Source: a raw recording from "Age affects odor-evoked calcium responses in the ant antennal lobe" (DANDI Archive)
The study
The authors use volumetric two-photon calcium imaging of the antennal lobe in living clonal raider ants (Ooceraea biroi) to ask whether odour coding differs between young, nurse-like ants (about two weeks old) and older, forager-like ants (about two months old). Ants received five general odorants or two alarm pheromones at 3% or 48%, or paraffin oil solvent.

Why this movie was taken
It is one trial of many in that comparison, not chosen for its content: a 61-day-old worker given 3% isopropanol, a general odorant, triggered from 2.4 to 7.4 s. GCaMP6s reports calcium in Orco-positive olfactory sensory axons in the glomeruli of the right antennal lobe (up lateral, right anterior; the picture may be rotated or mirrored). Top row: mean of 4 planes 25-70 µm deep; bottom: mean of 4 planes 85-130 µm deep. Left: fluorescence; right: dF/F against the first 3 volumes (dark grey no change, brighter a rise, black a fall). 40 volumes, 1.21 s apart, 0-47.18 s; 0.385 µm per pixel. Only 8 of 33 planes are used, so other glomeruli are missed. Planes are aligned in x and y only; depth motion can give flicker or mottling, and bleaching slow dimming.

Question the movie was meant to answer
Does calcium in the imaged glomeruli change around the isopropanol stimulus, and if so where, when and in which direction?

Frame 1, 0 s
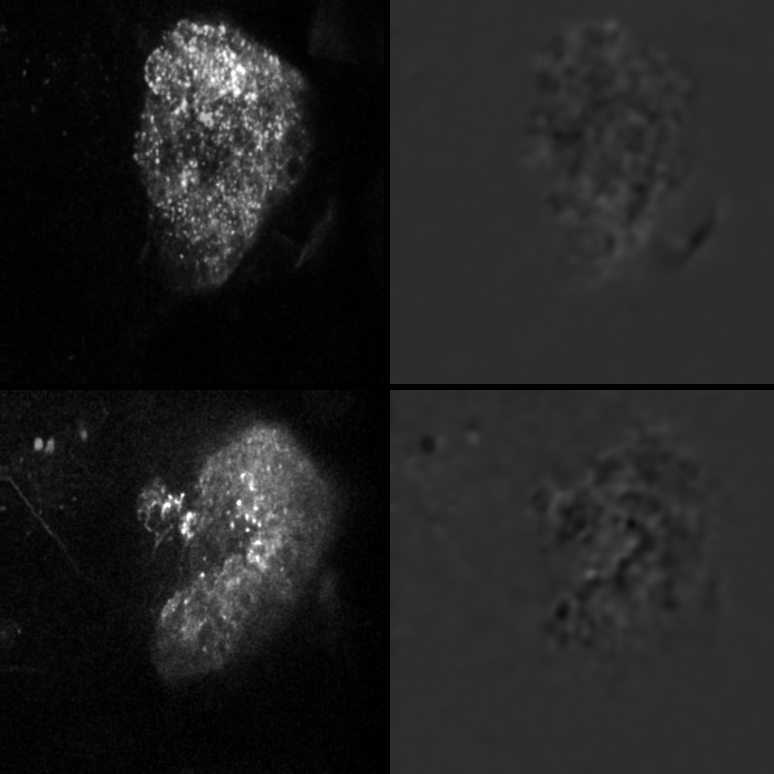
The ant's right antennal lobe is the first relay for smell. Olfactory sensory neurons in the antenna send axons here, and in insects generally those expressing the same odorant receptor converge on the same glomerulus, where they synapse onto projection neurons and local interneurons. Receptors work with the co-receptor Orco as cation channels, so an effective odorant makes the axons fire and calcium enter their terminals. GCaMP6s is in these Orco-positive axons, so it reports the lobe's sensory input, not the projection-neuron output. Isopropanol at 3% will test which glomeruli, if any, this forager-aged worker recruits.

The lobe is now at rest, before odour. Sensory terminals fill the shallow neuropil with dense bright puncta, probably varicosities, although indicator aggregates could look similar. Deeper, labelled neuropil curves around a dimmer region that presumably holds fewer Orco-positive terminals, and a small bright cluster beside it may be a separate glomerular group or incoming axons. This brightness combines indicator amount with resting calcium, so bright spots need not be active ones. The dF/F shows only fine, mixed light and dark mottling, with no glomerulus-sized rise or fall. Because this volume is part of its own baseline, that flatness is partly built in, and small tissue movements could explain the mottling.

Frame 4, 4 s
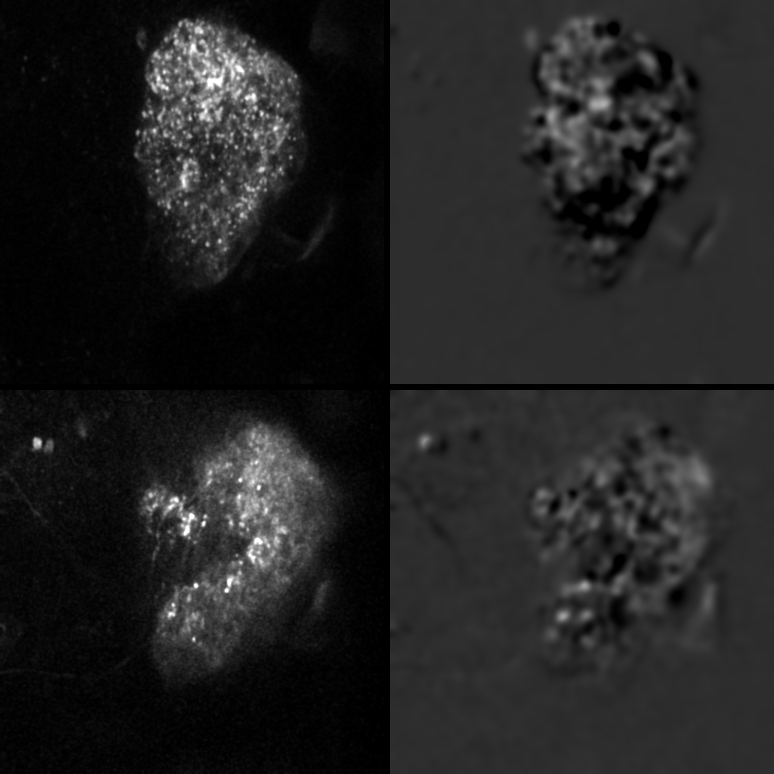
The lobe has probably shifted in depth about a second after the odour was triggered, so a calcium response cannot yet be separated from movement. The tissue held steady through the first three volumes, then changed within one. Shallow terminals show a different set of puncta, the small bright cluster beside the deep neuropil has a new outline, and fine processes outside the lobe fade or appear. Odour-evoked calcium should brighten terminals in place, not rearrange them or alter structures outside the neuropil.

The dF/F fits this reading, with rises and falls tightly interleaved across both depths. The dark band in the medial shallow neuropil could be reduced calcium in inhibited axons, but labelled tissue leaving the plane is likelier. A smoother rise at the lateral-anterior edge of the deep neuropil is the best candidate response, though only if it persists or grows. The ant may have moved in reaction to the odour or airflow, or spontaneously; one trial cannot tell.

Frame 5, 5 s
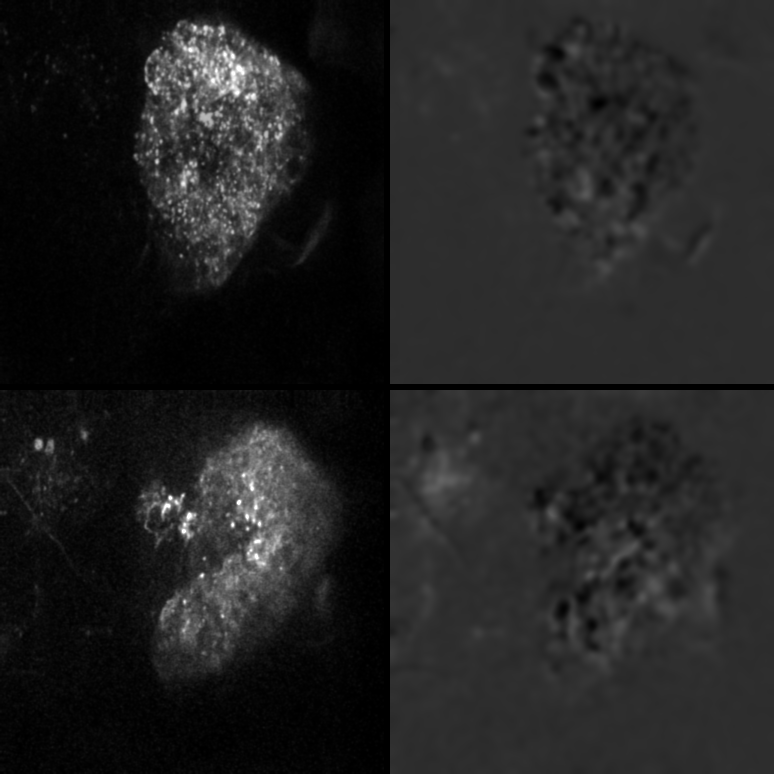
Fine labelled fibres outside the lobe, posterior and lateral to it, have switched on within one volume, about 2.5 s into the odour. Beaded puncta there brighten at both depths, the whole deep patch by about three quarters, while two bright landmarks beside them stay in place. During the lobe's shift one volume earlier these puncta did not brighten, so movement is a poor explanation and a calcium rise fits best. Which neurons they belong to is unknown; they could be Orco-positive axons or other cells carrying the indicator. Airflow, or the ant's reaction to the puff, could drive them as well as isopropanol. In honeybees, pulses of clean air alone raise calcium in the antennal lobe (PMC8691435).

The lobe itself has mostly moved back toward its resting depth, and its sensory terminals show no clear response. The deep lateral-anterior rise, the best candidate so far within the lobe, has vanished and that area is slightly below baseline. Slow GCaMP6s decay would normally leave some signal, so movement probably explains it, although a brief, quickly adapting response cannot be excluded. The medial shallow dark band has gone too, which favours tissue leaving and re-entering the plane over inhibited axons. Mild, patchy dimming within the lobe is probably residual displacement.

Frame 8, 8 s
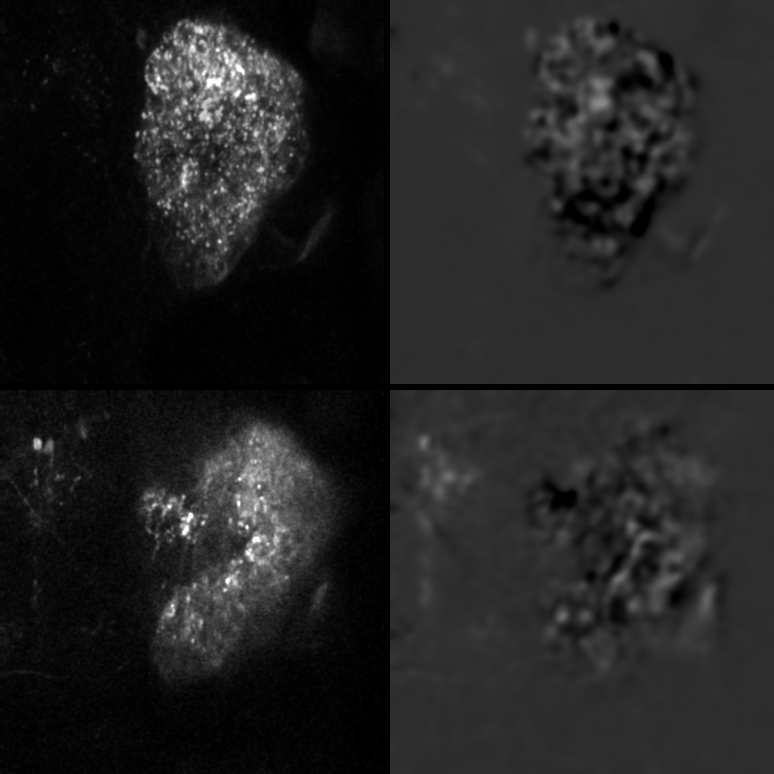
The fine fibres posterior and lateral to the lobe stay active through the rest of the isopropanol pulse, while the lobe's own sensory terminals show no convincing response. The fibres' puncta keep the same arrangement from 5 to 8 s and remain about two thirds to three quarters above baseline, even when the lobe moves again at 8 s. A signal that holds its pattern through that movement is probably calcium. Within the lobe from 5 to 7 s the puncta mostly hold their places, the dF/F mottling softens, and no glomerulus-sized patch builds up.

At 8 s, about a second after the odour ends, the 4 s shift partly returns within one volume. The medial shallow band goes dark, puncta rearrange, and a faint rise reappears at the deep lateral-anterior edge while a process anterior to the lobe also brightens. That recurrence with movement further weakens the deep rise as a response, although an off-response is possible.

The hooked strands of the small deep cluster dim by about a fifth by 7 s, within one volume and without changing their outline. Reduced calcium would explain this, as would a small local depth shift; bleaching would be more gradual. Both lobe shifts follow a stimulus switch, so airflow changes or the ant's reaction to them may be the cause; coincidence remains possible.

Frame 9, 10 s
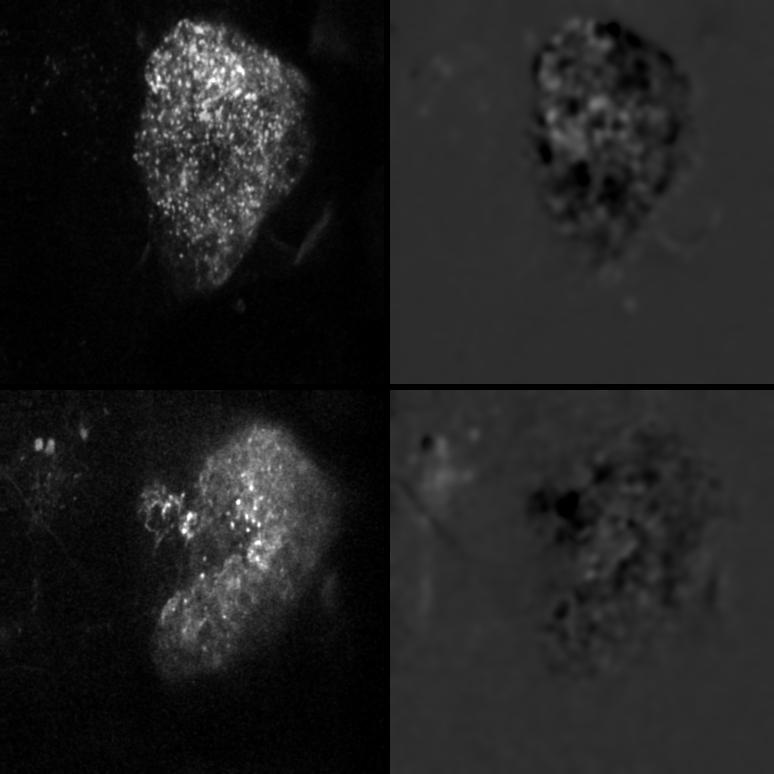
The fibres posterior and lateral to the lobe begin to dim now that the odour has ended, falling from about two thirds to half above baseline in place. Such a decline after offset fits calcium clearing from GCaMP6s. The lobe meanwhile moves again within about one volume, and its sensory terminals still show no clear isopropanol response, on or off. The deep lateral-anterior rise has gone for the second time, together with the process beside it. Their abrupt joint loss contrasts with the gradual fading of the fibres and favours movement.

The tissue has not simply returned to rest. Some shallow medial puncta reappear, but a bright streak in the posterior neuropil is lost and dark patches now lie there and along the lobe's rim. A patchy rise in the mid-posterior shallow neuropil could be weak late activity, but it is broken up by dark spots and needs to persist in place to count.

The small deep cluster stays dark, mainly in its hooked strands. These keep the looped outline they had before the odour, so the dimming happens in place. A fall in calcium is therefore a serious possibility, although a slight depth shift cannot be excluded.

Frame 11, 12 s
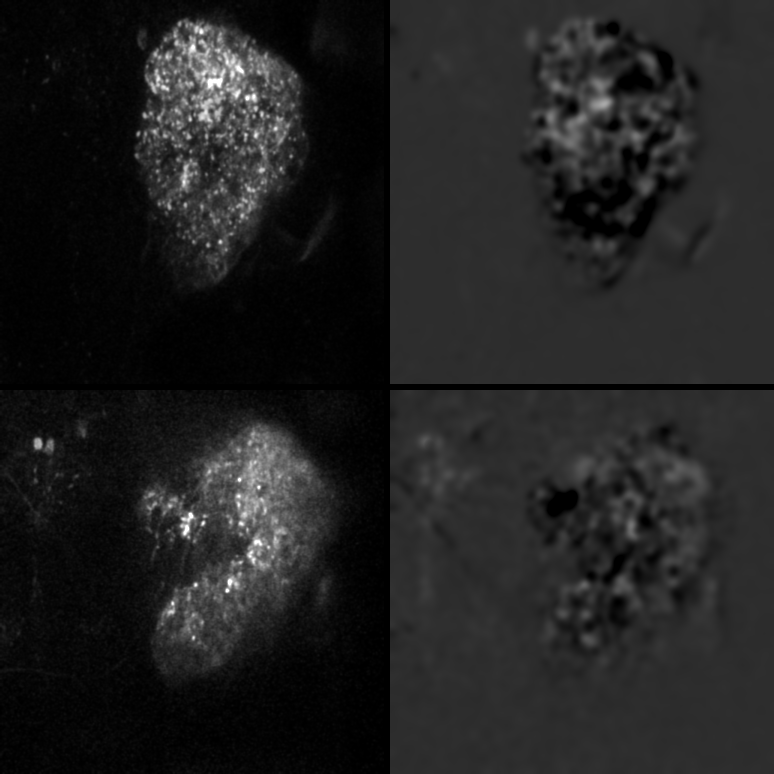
The posterior-lateral fibres keep fading, from about 40% above baseline at 11 s to about 25% at 12 s, and show no jump when the lobe moves. That steady decline after the odour supports a calcium signal there. The lobe itself settles and is then displaced a third time, and no glomerular response has emerged about 4.7 s after the odour ended. At 11 s the shallow terminals are nearly back at baseline and the mid-posterior rise has gone; it returns at 12 s only with movement, which argues against late odour activity.

At 12 s puncta rearrange within one volume, the medial shallow band turns as dark as at 4 s, and the deep lateral-anterior rise reappears beside new dark spots. That recurrence without odour makes depth displacement the best reading. With no stimulus switch nearby, it also weakens my earlier link to airflow; spontaneous body or gut movements are possible causes.

The hooked strands of the small deep cluster are about a third dimmer than before the odour even at 11 s, when the main lobe is near rest and the strands keep their original outline. Whole-lobe movement does not explain this. A real fall in calcium fits, though a small local depth change remains possible.

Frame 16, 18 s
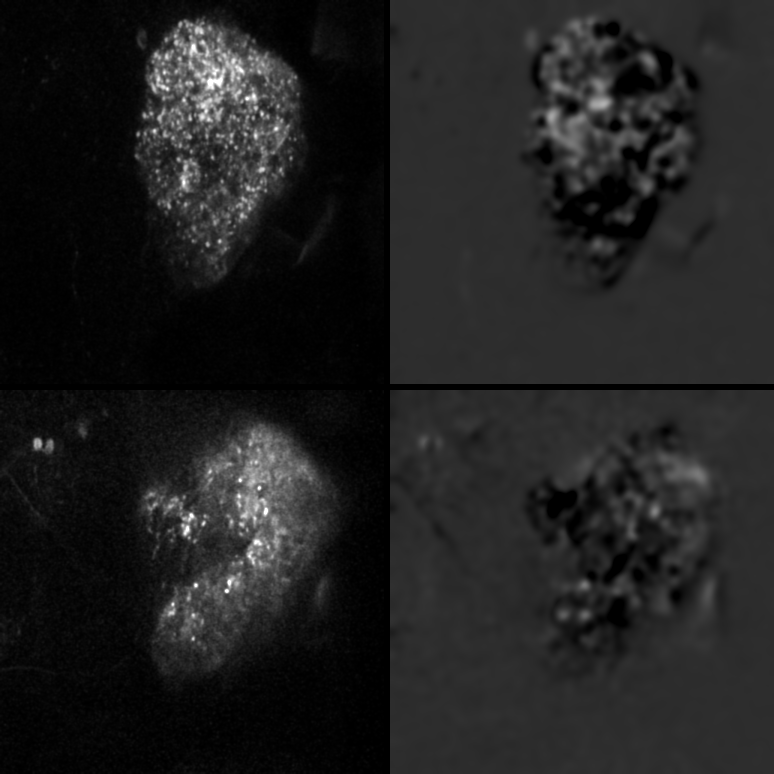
The posterior-lateral fibres return to baseline by about 15 s and stay there while the lobe remains displaced. Their rise thus outlasted the pulse by several seconds and then ended independently of the lobe's position, as an odour-timed calcium signal would. The lobe now holds its displacement instead of springing back, and its sensory terminals still give no convincing response 5-11 s after the odour ended. From 12 to 18 s the shallow puncta largely keep their new arrangement, with the medial dark band and the mid-posterior rise both held in place. Earlier shifts reversed within a volume or two, so the ant has probably settled into a different posture or internal pressure, though slow relaxation of the tissue is possible.

The deep lateral-anterior rise strengthens by 13 s and then lasts. My 4 s test of persistence was too lenient, because tissue that stays displaced also gives a lasting signal. This rise has accompanied each displacement, which still favours movement, although a late calcium increase there cannot be excluded. The labelled process outside the lobe brightens at 13 s, nearly vanishes at 15 s and then returns, suggesting a smaller shift within the held position.

The small deep cluster remains dark, but with the lobe displaced its brightness cannot be compared directly with rest.

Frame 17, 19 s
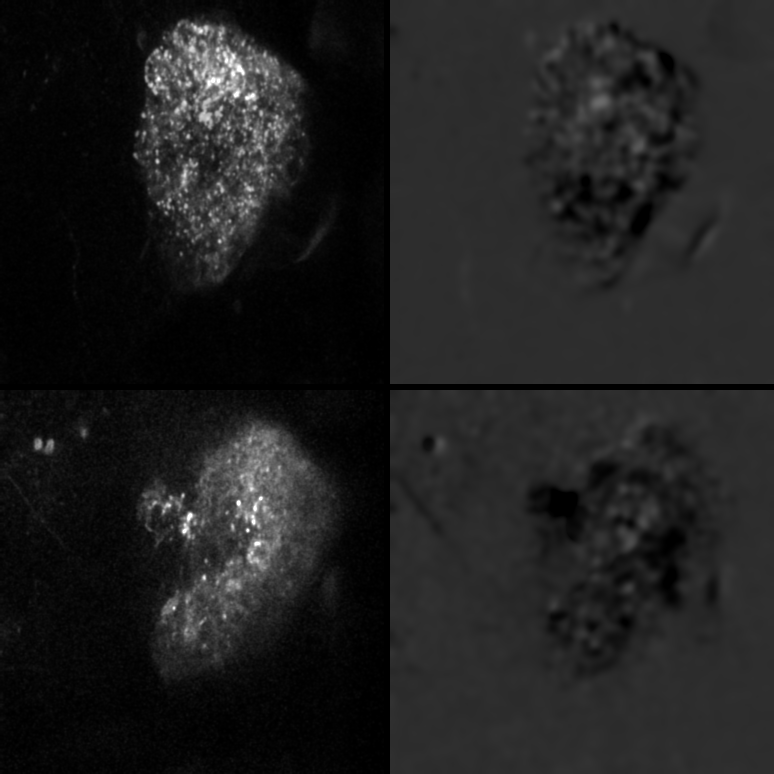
The lobe gives up the position it held for about six seconds and moves back toward, though not fully to, its resting depth; about 12 s after the odour, the sensory terminals still show no convincing response. Within one volume the shallow puncta rearrange, the medial dark band breaks up and weakens, and the deep lateral-anterior rise disappears. The labelled process outside the lobe flips from above to below baseline at the same moment. That shared timing strengthens movement over a late calcium increase. It also means the posture or pressure change I proposed at 18 s was temporary.

The return is incomplete: a new dark patch lies along the anterior edge of the deep neuropil, probably because tissue there is now at a different depth or tilt. The mid-posterior shallow rise survives only faintly.

The small deep cluster stays dark, as at 11 s, while the main lobe recovers. Its strands are back in nearly their original arrangement, yet the hooked ones are still about 30% dimmer than before the odour. A lasting dimming in unmoved strands favours reduced calcium over displacement, though a slight change of depth or some local bleaching cannot be excluded.

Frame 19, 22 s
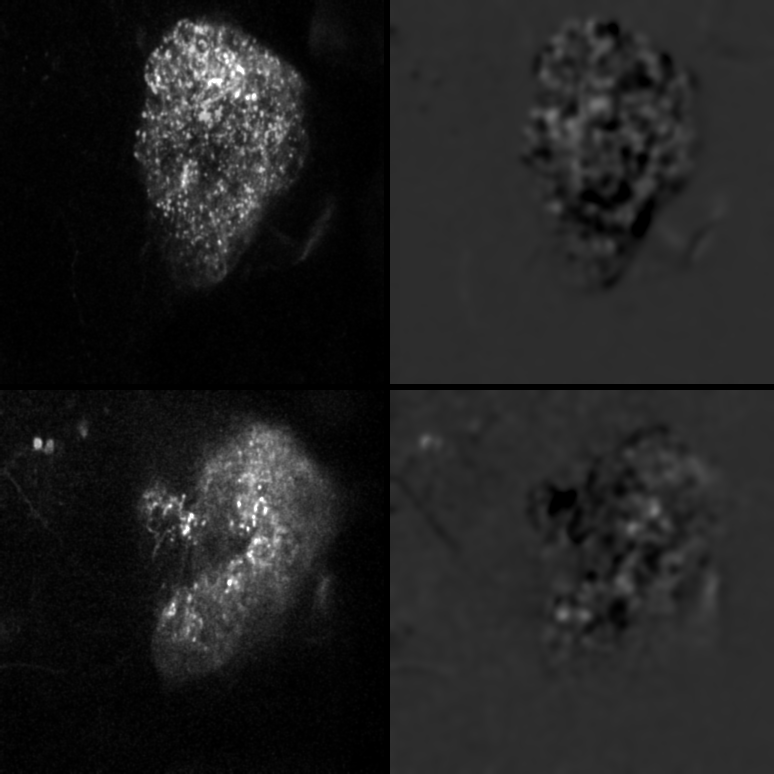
The lobe almost reaches its resting depth and is then displaced a fourth time, and the sensory terminals still show no convincing response about 13-15 s after the odour ended. At 21 s the shallow dF/F is nearly flat and the dark patch along the deep anterior edge has largely faded, supporting my view that it was residual displacement. One volume later the shallow puncta rearrange, the medial dark band returns, and a faint deep lateral-anterior rise reappears as the labelled process outside the lobe brightens, the same combination as in earlier shifts.

A small rise among the bright puncta of the central deep neuropil is visible at 19, 21 and 22 s, so it outlasts the near-rest moment. Slight displacement of bright puncta is the likelier cause, because small shifts there produce large changes, but weak local calcium remains possible.

The small deep cluster is still dark at 21 s, again pointing to a local change separate from the lobe's movement.

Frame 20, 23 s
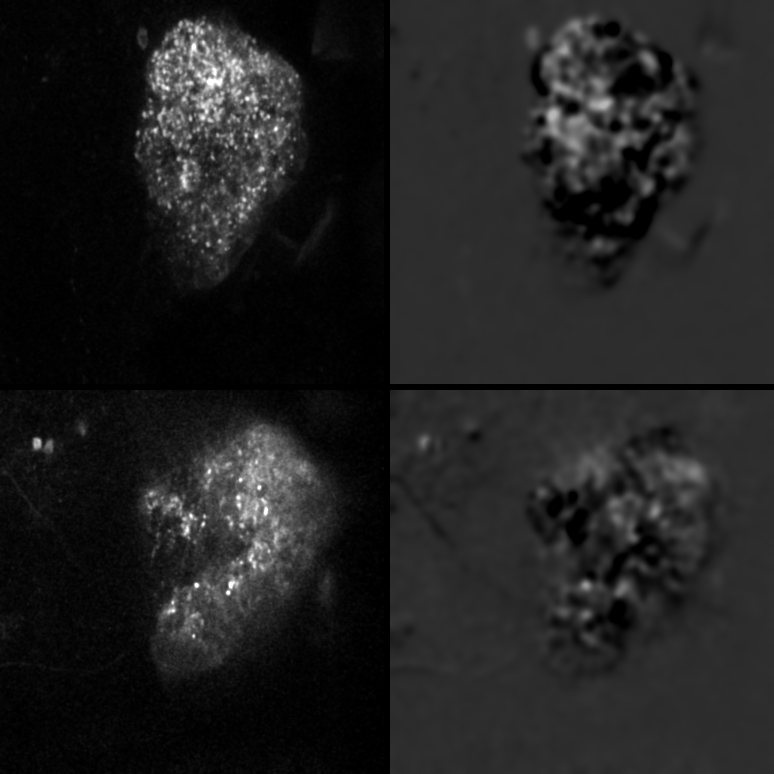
The lobe is pushed further along its fourth displacement, and the sensory terminals still show no convincing response about 15-16 s after the odour ended. The medial shallow band widens and darkens, while the mid-posterior shallow rise brightens and spreads laterally, still broken up by dark spots. A small ring-shaped labelled structure just outside the lobe's posterior-lateral edge comes back into view, as it did during the held displacement at 13-18 s. Its return with each strong displacement fits unidentified tissue entering the imaged depth better than activity in the terminals.

The deep lateral-anterior rise strengthens, but the labelled process outside the lobe fades almost to baseline. A thin process could cross its best focus and leave it as displacement grows, which might also explain its dip at 15 s.

The central deep rise takes on a broken ring outline beside a new dark strip, as at 15-18 s. Its change of form with the lobe's depth further undermines weak local calcium as its cause. In the small deep cluster the hooked strands partly brighten while the side facing the main neuropil darkens. Its terminals have also rearranged, so displacement now confounds any change in calcium.

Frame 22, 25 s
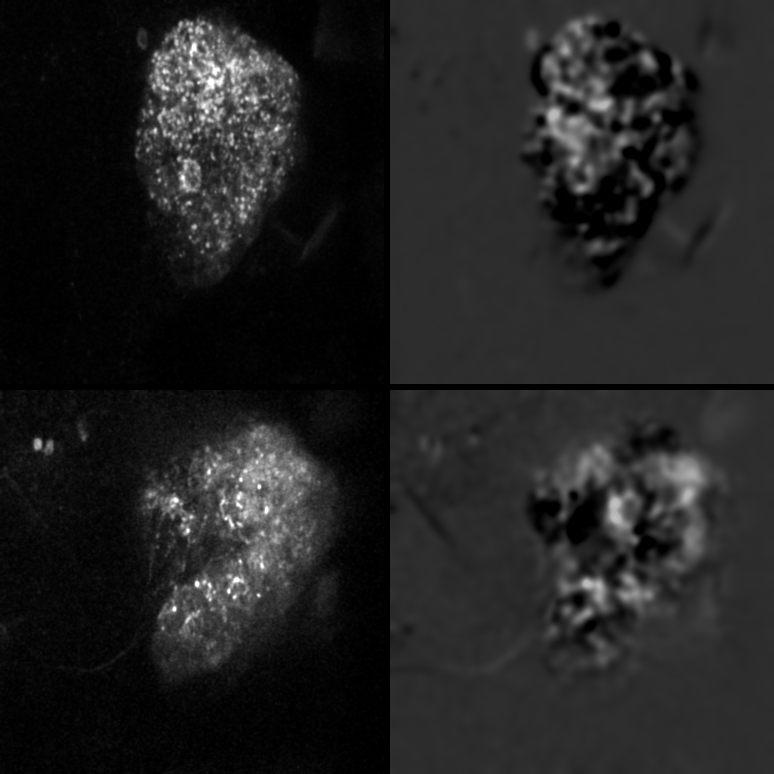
The lobe holds its displaced position through 24 s and is then pushed further within one volume, and about 18 s after the odour ended the sensory terminals still show no convincing response. At 25 s the deep puncta rearrange: the ring in the central neuropil, already faint at 23-24 s, becomes distinct, and another ring sharpens in the shallow posterior-medial neuropil. In honeybees and some other insects sensory axons end mainly in the outer shell of a glomerulus, so these rings are probably glomeruli now cut through a different level.

The deep dF/F rises strengthen along the lateral-anterior edge, over the central ring and in the medial neuropil, where a dark spot gives way to a rise. A thin fibre posterior to the medial lobe, barely visible at 23-24 s, brightens and lengthens toward the lobe in the same volume. That favours displacement over such widespread activation, although added calcium cannot be excluded.

In the small deep cluster the side facing the main neuropil dims further as strands trail medially, while the hooked strands are rearranged. Most of this change is therefore displacement of its axons rather than inhibition.

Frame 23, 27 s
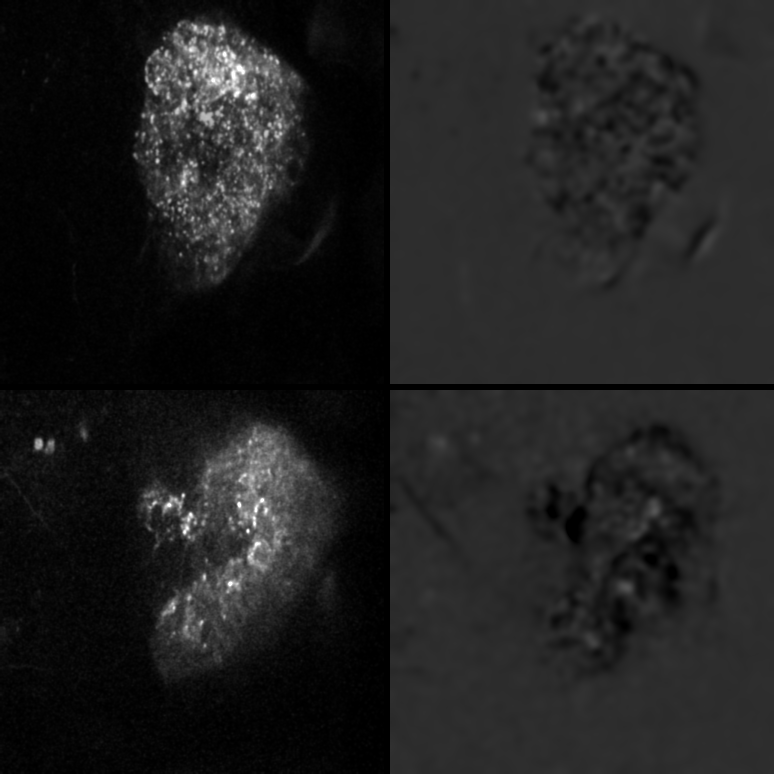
The lobe springs back to near its resting depth within one volume, and about 19 s after the odour ended the sensory terminals still show no convincing response. The shallow dF/F flattens to fine, slightly dark mottling as the ring-shaped terminal group in the posterior-medial neuropil disappears. In the deep neuropil, the lateral-anterior, central and medial rises collapse together, while the fibre posterior to the medial lobe fades almost from view. GCaMP6s would be unlikely to lose such strong, widespread signals so abruptly, so their shared loss supports displacement over activation at 25 s.

A few dark patches and small rises among the deep puncta probably reflect incomplete return; bleaching may add to the mild overall dimming.

The small deep cluster regains its looped outline, but its dimming has changed place. The hooked strands have recovered from about 70% of their baseline brightness at 21 s to about 85%, whereas the puncta facing the main neuropil have fallen to about 80%. Such opposite changes in strands back in their original arrangement suggest that calcium or slight tilt differs between two groups of axons. A simple lasting displacement of the whole cluster explains them less well.

